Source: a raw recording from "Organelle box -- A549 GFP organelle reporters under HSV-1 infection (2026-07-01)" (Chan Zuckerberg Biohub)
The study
Live A549 human lung adenocarcinoma cells, each well carrying one GFP-tagged organelle marker, are left uninfected or infected with mCherry-tagged herpes simplex virus 1 (HSV-1) at MOI 3 and imaged on a spinning-disk confocal.

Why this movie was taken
It is one of 16 infected fields (well B3) for the marker SLC3A2; 9 uninfected fields (well A3) are the controls. Fields of one well may overlap and are not independent replicates. Nobody chose it for what it shows. Four panels show the same field: top left, GFP-tagged SLC3A2 (plasma membrane marker), a maximum projection that may not span the cells' whole depth; top right, label-free phase, one plane; bottom left, the virus's mCherry, which fills infected cells, one plane; bottom right, Hoechst (DNA), one plane. There are 7 frames, at 0, 3, 6, 9, 12, 15 and 18 h after virus was added; 0.351 µm per pixel. Cells can move, divide or detach unseen between frames. Fluorescence is shown at fixed contrast with gamma 0.7; the brightest parts can saturate. Bleaching, drift and focus are not corrected.

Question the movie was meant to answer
What, if anything, changes in the plasma membrane marker, cell shape, nuclei and viral mCherry signal over 18 h after virus is added, and when?

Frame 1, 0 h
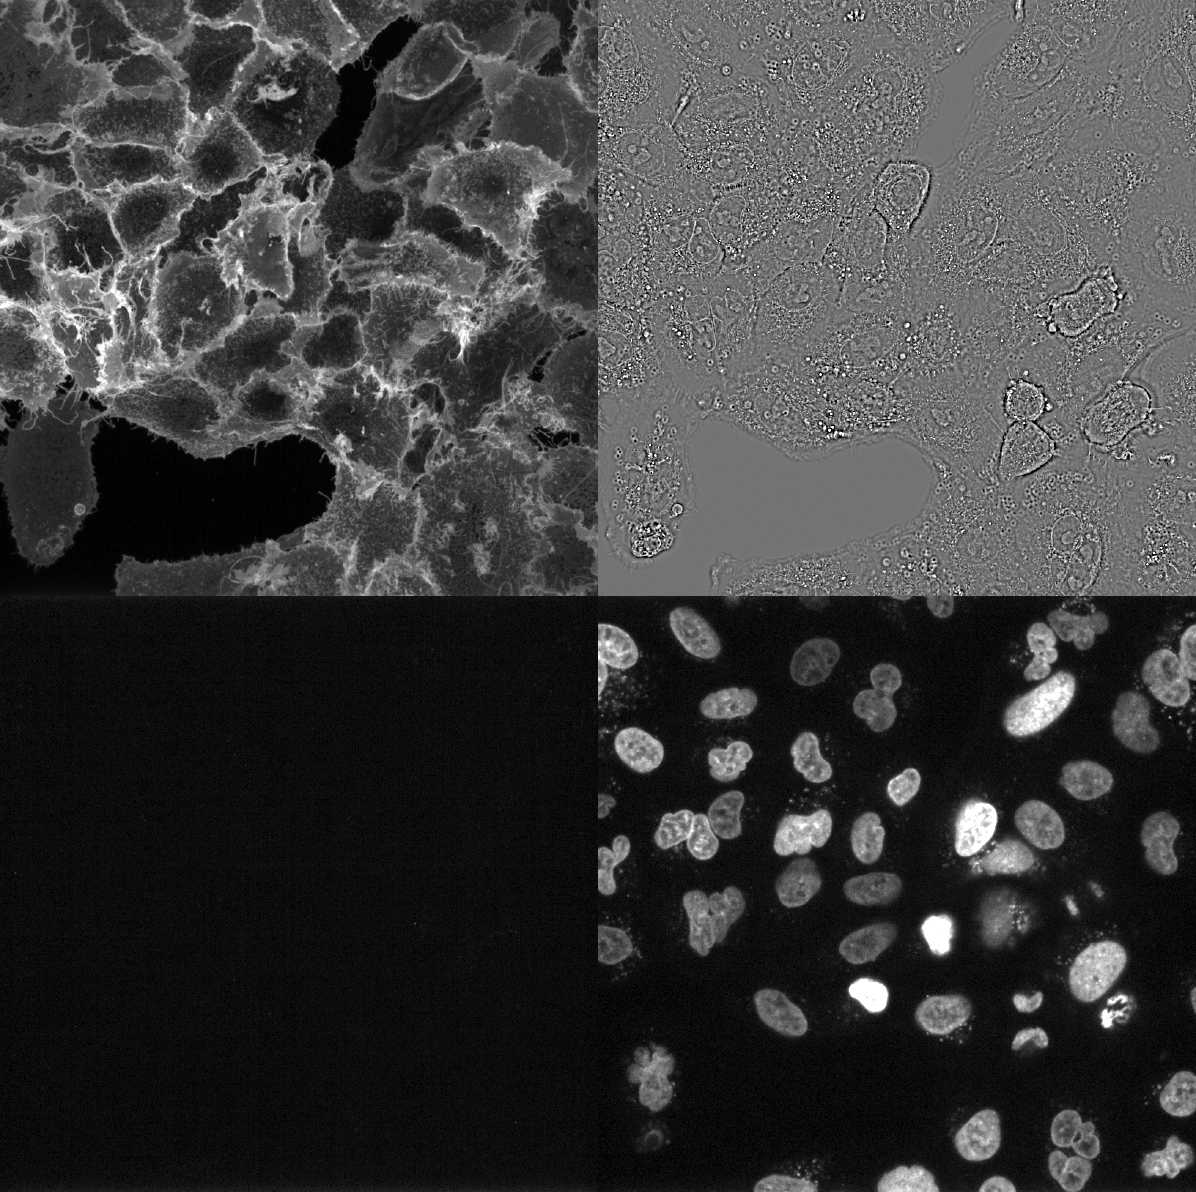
These A549 lung carcinoma cells form an epithelial-like sheet, and each carries GFP on SLC3A2 (CD98hc), the heavy chain that brings amino acid transporters such as LAT1 to the surface and also associates with β1 integrins. The marker therefore reports both the membrane outline and a protein tied to nutrient uptake and adhesion. HSV-1 is known to fuse in at the surface or from endosomes, deliver its DNA to the nucleus, express genes in a cascade and replicate there, remodelling chromatin and cytoskeleton. The experiment asks when those effects show here.

At 0 h the cells look uninfected: mCherry is at background, as expected before viral genes have been expressed, so this says nothing about which cells have taken up virus. SLC3A2 lines the cell borders and fills fine protrusions, and spread cells surround a few open gaps. The population is cycling: one rounded cell has condensed chromosomes, and two others hold separated chromatin sets, in anaphase or telophase. Most of this rounding is mitotic, but one thickened cell has a compact interphase-like nucleus, so later rounding needs checking against DNA. Many interphase nuclei are already lobed or clustered and a few are compact and very bright, as in uninfected wells, so such shapes alone cannot be credited to virus.

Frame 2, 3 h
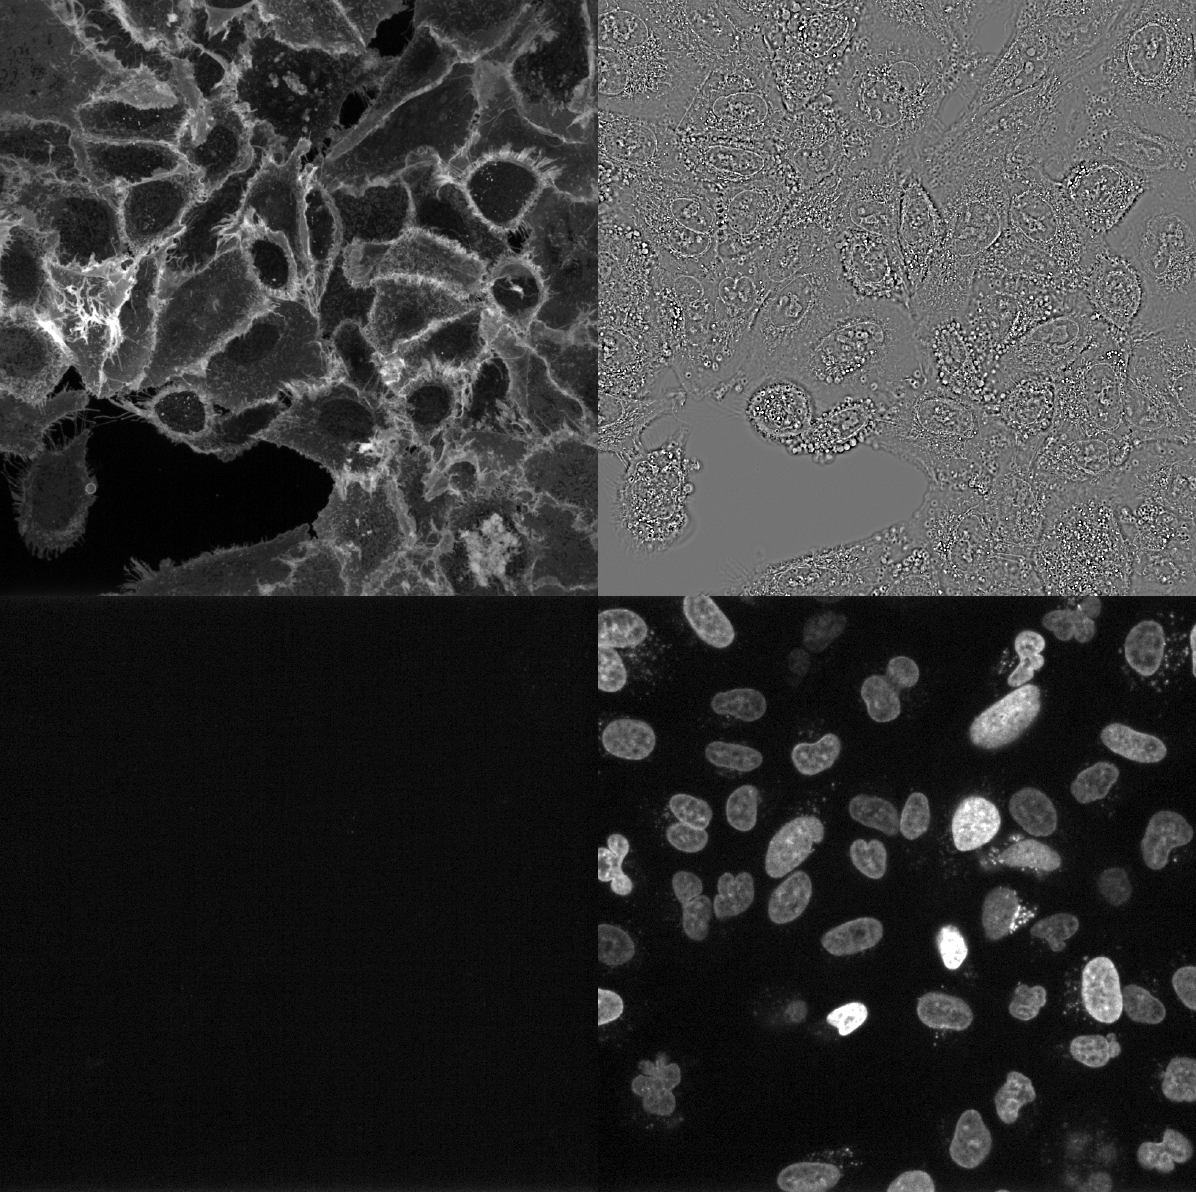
Viral gene expression is at most barely starting: mCherry remains at background except for a trace, just above noise, in one spread cell at the sheet's edge. Viral genes may already be active elsewhere, but reporter protein needs time to accumulate and mature.

The dividing cells have moved on. The condensed and separating chromosomes are gone, and interphase-like nuclei lie nearby, probably the daughters. With so few cells, the lack of new mitoses does not show a viral cell-cycle block.

A handful of cells, including two beside the large gap, have instead pulled in and thickened without mitotic chromosomes, so this rounding is not mitotic. One of those two is already blebbing along its free edge; its compact bright nucleus looked that way at 0 h. SLC3A2 rings several of them with short spikes, probably retraction fibres left at old adhesions; their dark centres may only mean the upper membrane lies outside the projection. Early viral effects on actin or adhesion, stress, or slow respreading after division could explain it. Average SLC3A2 signal over the cells is down by about a fifth although they still cover as much ground, a first decline that uninfected wells do not show.

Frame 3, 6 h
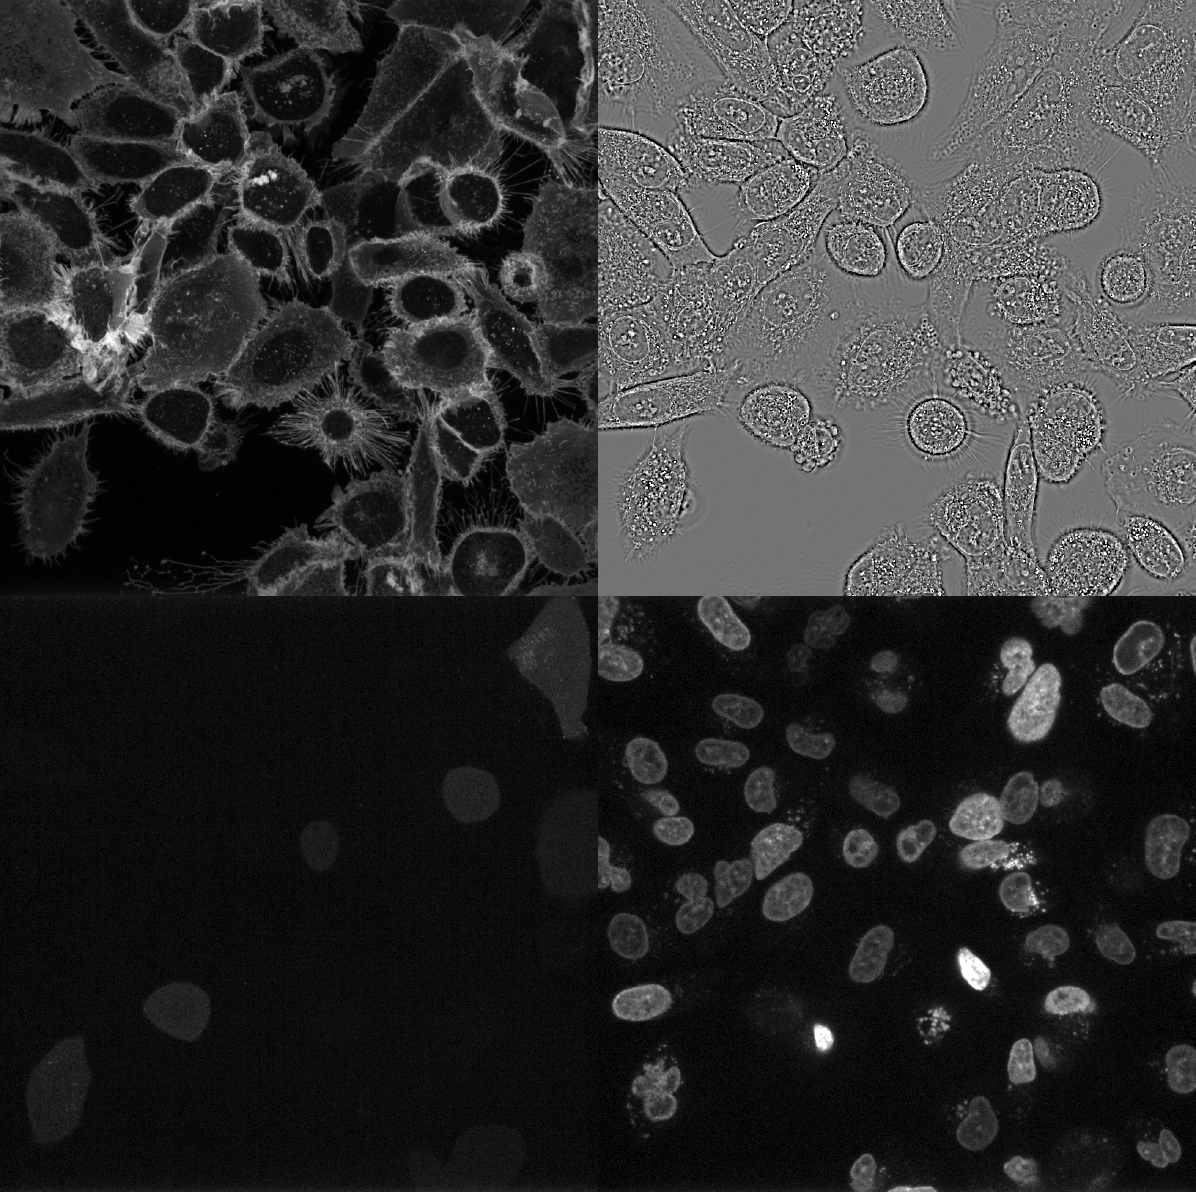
Viral gene expression has become clearly detectable, unevenly: about seven or eight cells now carry weak mCherry filling the cell body. Differences in virus dose or cell state could explain the spread.

The sheet is loosening. Cells contract and open gaps between neighbours, and the sheet margin at the large gap has pulled back, leaving long SLC3A2-bearing fibres where it had been attached. SLC3A2 still outlines the cells, but its signal has dropped sharply, to about half the 0 h level over cell-covered area. Rounding takes some membrane out of view, yet a flat, isolated cell also dims by over a third, and uninfected wells stay level, so bleaching alone is an unlikely cause. Reduced synthesis, faster turnover or internalisation could contribute. Rounding and reporter match poorly: some mCherry-positive cells remain spread, while several rounded cells are still negative. Those may be infected below detection, or stressed; one with radial fibres and clumped DNA could be mitotic.

Two rounded neighbours, one reporter-positive, have nuclei with conspicuous DNA-poor cavities, either viral replication compartments displacing chromatin or nucleoli. A reporter-negative cell at the gap has shrunk and blebbed, and its bright nucleus has halved in area: it may be dying, though strong contraction alone could look like this.

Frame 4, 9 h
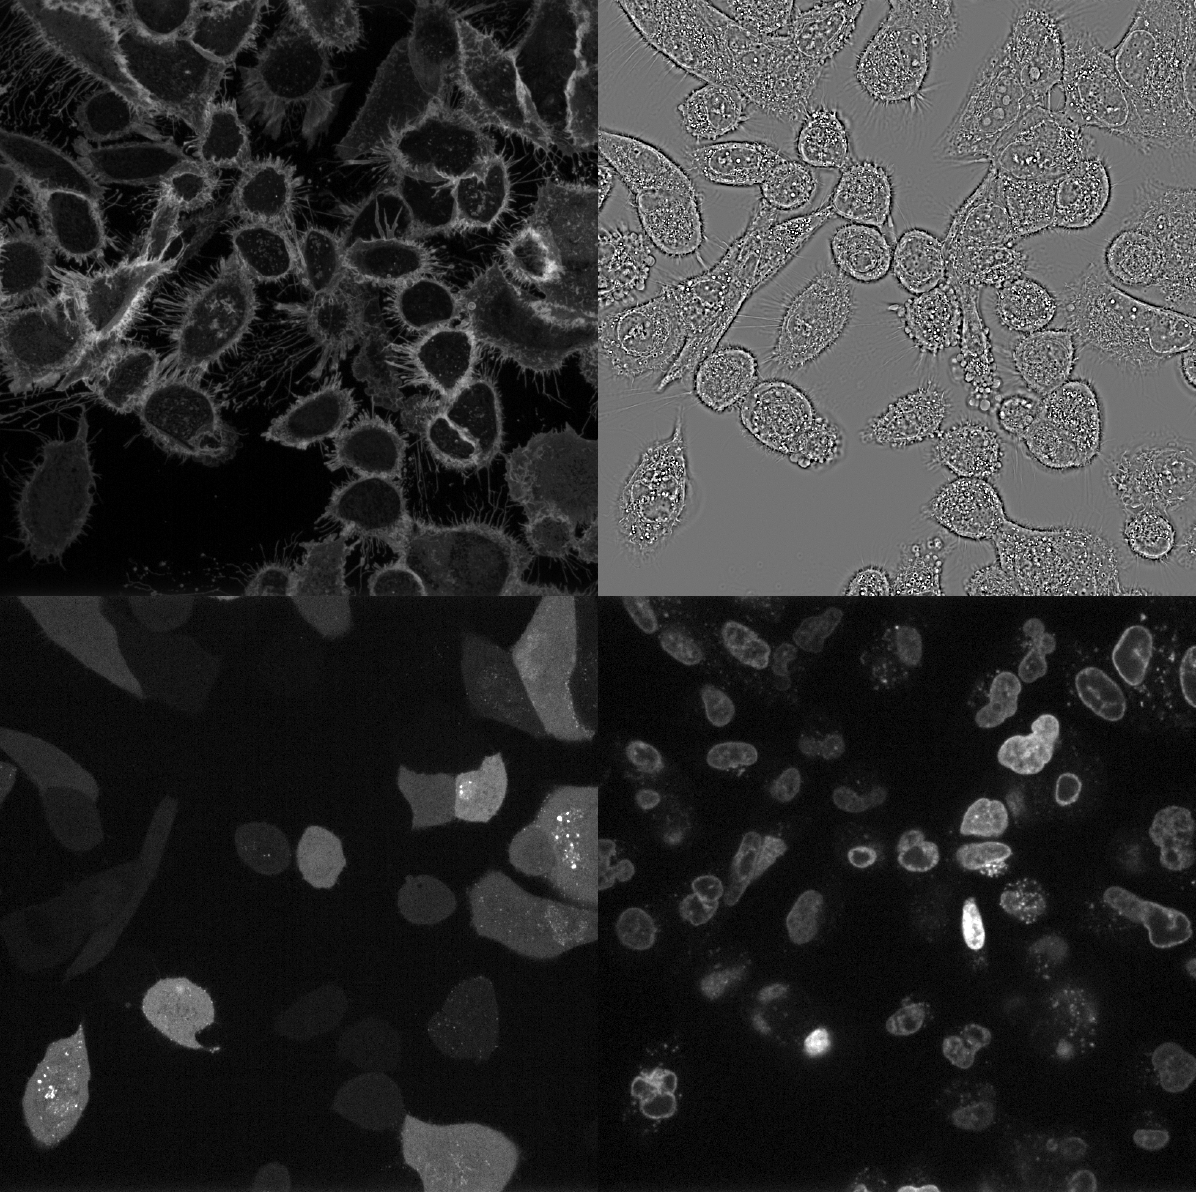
Viral expression is now widespread: about twenty or more cells carry mCherry, and most early-positive cells have brightened strongly, while newcomers remain dim. The spread suggests staggered onset or different rates of expression. Several bright cells also hold mCherry puncta. In one large cell they lie among the chromatin of its nucleus, and another cell's nucleus is brighter than its cytoplasm, so much of this is probably nuclear reporter; puncta well away from nuclei may be vesicular.

Nuclei give the strongest evidence of productive infection. Both rounded neighbours noted at 6 h are now reporter-positive, and their DNA-poor cavities have enlarged until Hoechst-stained chromatin forms rims. Similar rims or cavities appear in other mCherry-positive cells, favouring viral replication compartments pushing host chromatin outward over nucleoli alone.

The sheet has contracted further, leaving SLC3A2-bearing retraction fibres across wider gaps. One broadly spread cell has narrowed to a spindle while still mCherry-negative, whereas some bright cells remain flat, so contraction still does not track reporter. SLC3A2 persists at cell edges but keeps dimming, to about 40% of its starting level. Two faintly positive cells lie near the suspected mitotic cell's former position, possibly its daughters.

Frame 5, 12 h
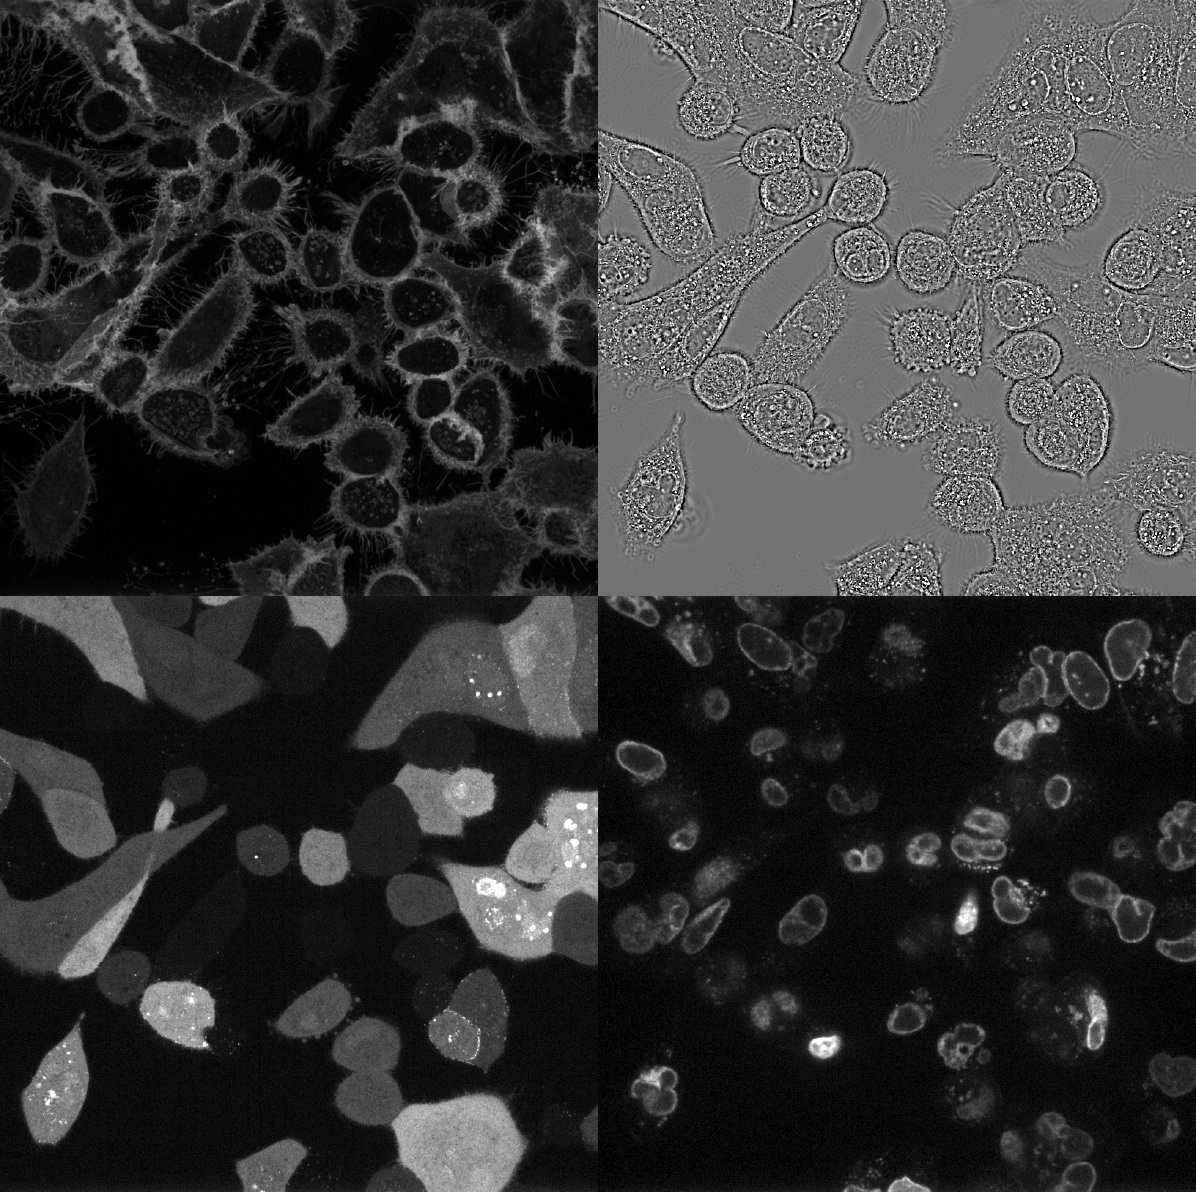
Viral expression has reached most of the field: nearly all early-positive cells have brightened, and a faint slender cell and its broad neighbour now express strongly. Others remain faint, including the cell that narrowed to a spindle while negative, which is only now just above background. In strongly expressing cells mCherry has gathered into large bodies lying within the DNA-poor interiors of Hoechst-rimmed nuclei, so they are probably nuclear accumulations, perhaps in viral compartments; a tagged HSV capsid protein can aggregate in nuclei (PMC3432071), though this tag is unknown. In another pair, puncta line the cell contact.

Chromatin margination has spread: many nuclei show smooth Hoechst rims, consistent with expanding replication compartments.

Cells also appear to fuse. Near one edge, SLC3A2-rich borders between a dim-positive cell and two negative neighbours have disappeared, leaving one broad cell with even mCherry and at least three nuclei. In the sheet's centre, two separately outlined, reporter-negative cells have become one round, faintly positive cell with two nuclei. HSV-driven fusion is the likeliest explanation, though overlap cannot be excluded.

Contraction has slowed. SLC3A2 persists at edges, dimmer still, while dots and rings up to about 2 µm across multiply within the dark centres of rounded cells: internalised membrane, or surface protrusions seen end-on.

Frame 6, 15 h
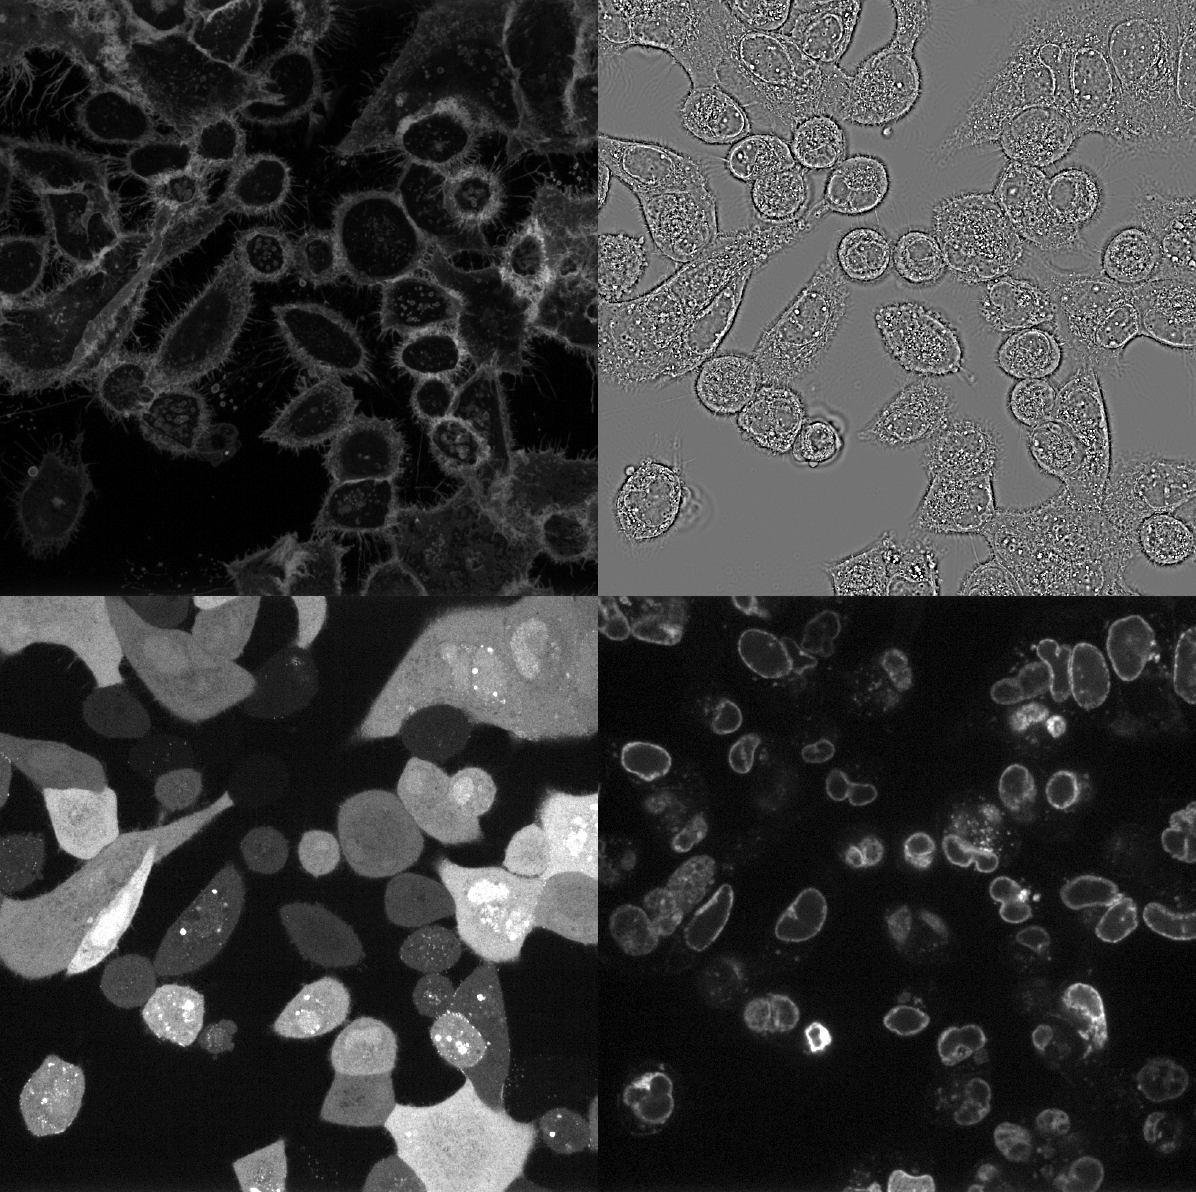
Viral expression now reaches nearly every cell, and late starters are catching up: the long cell in the central gap, barely positive at 12 h, brightens more than tenfold and gains mCherry puncta inside its rimmed nucleus. Puncta also spread or enlarge elsewhere, so their appearance does not require strong reporter expression.

Cell fusion gains support. In the broad multinucleate cell, the step in mCherry between it and its brighter neighbour has evened out, as expected if their cytoplasms mixed, although an SLC3A2 line still runs between them. An adjoining pair likewise becomes more alike, although separate expression could explain that.

Rounding is not one-way. One rounded, spiky cell has become a lens shape and others re-form broader contacts, while the isolated spindle beside the large gap rounds up. A small cell with a very bright nucleus has vanished, through detachment, death or merger. The blebbed cell at the gap now expresses mCherry, and its bright chromatin has opened around DNA-poor cavities, so it was alive and infected rather than dying at 6 h.

More nuclei show thin Hoechst rims. SLC3A2 still marks cell edges, with dots and rings over many cell bodies, but its signal is now under a third of the 0 h level.

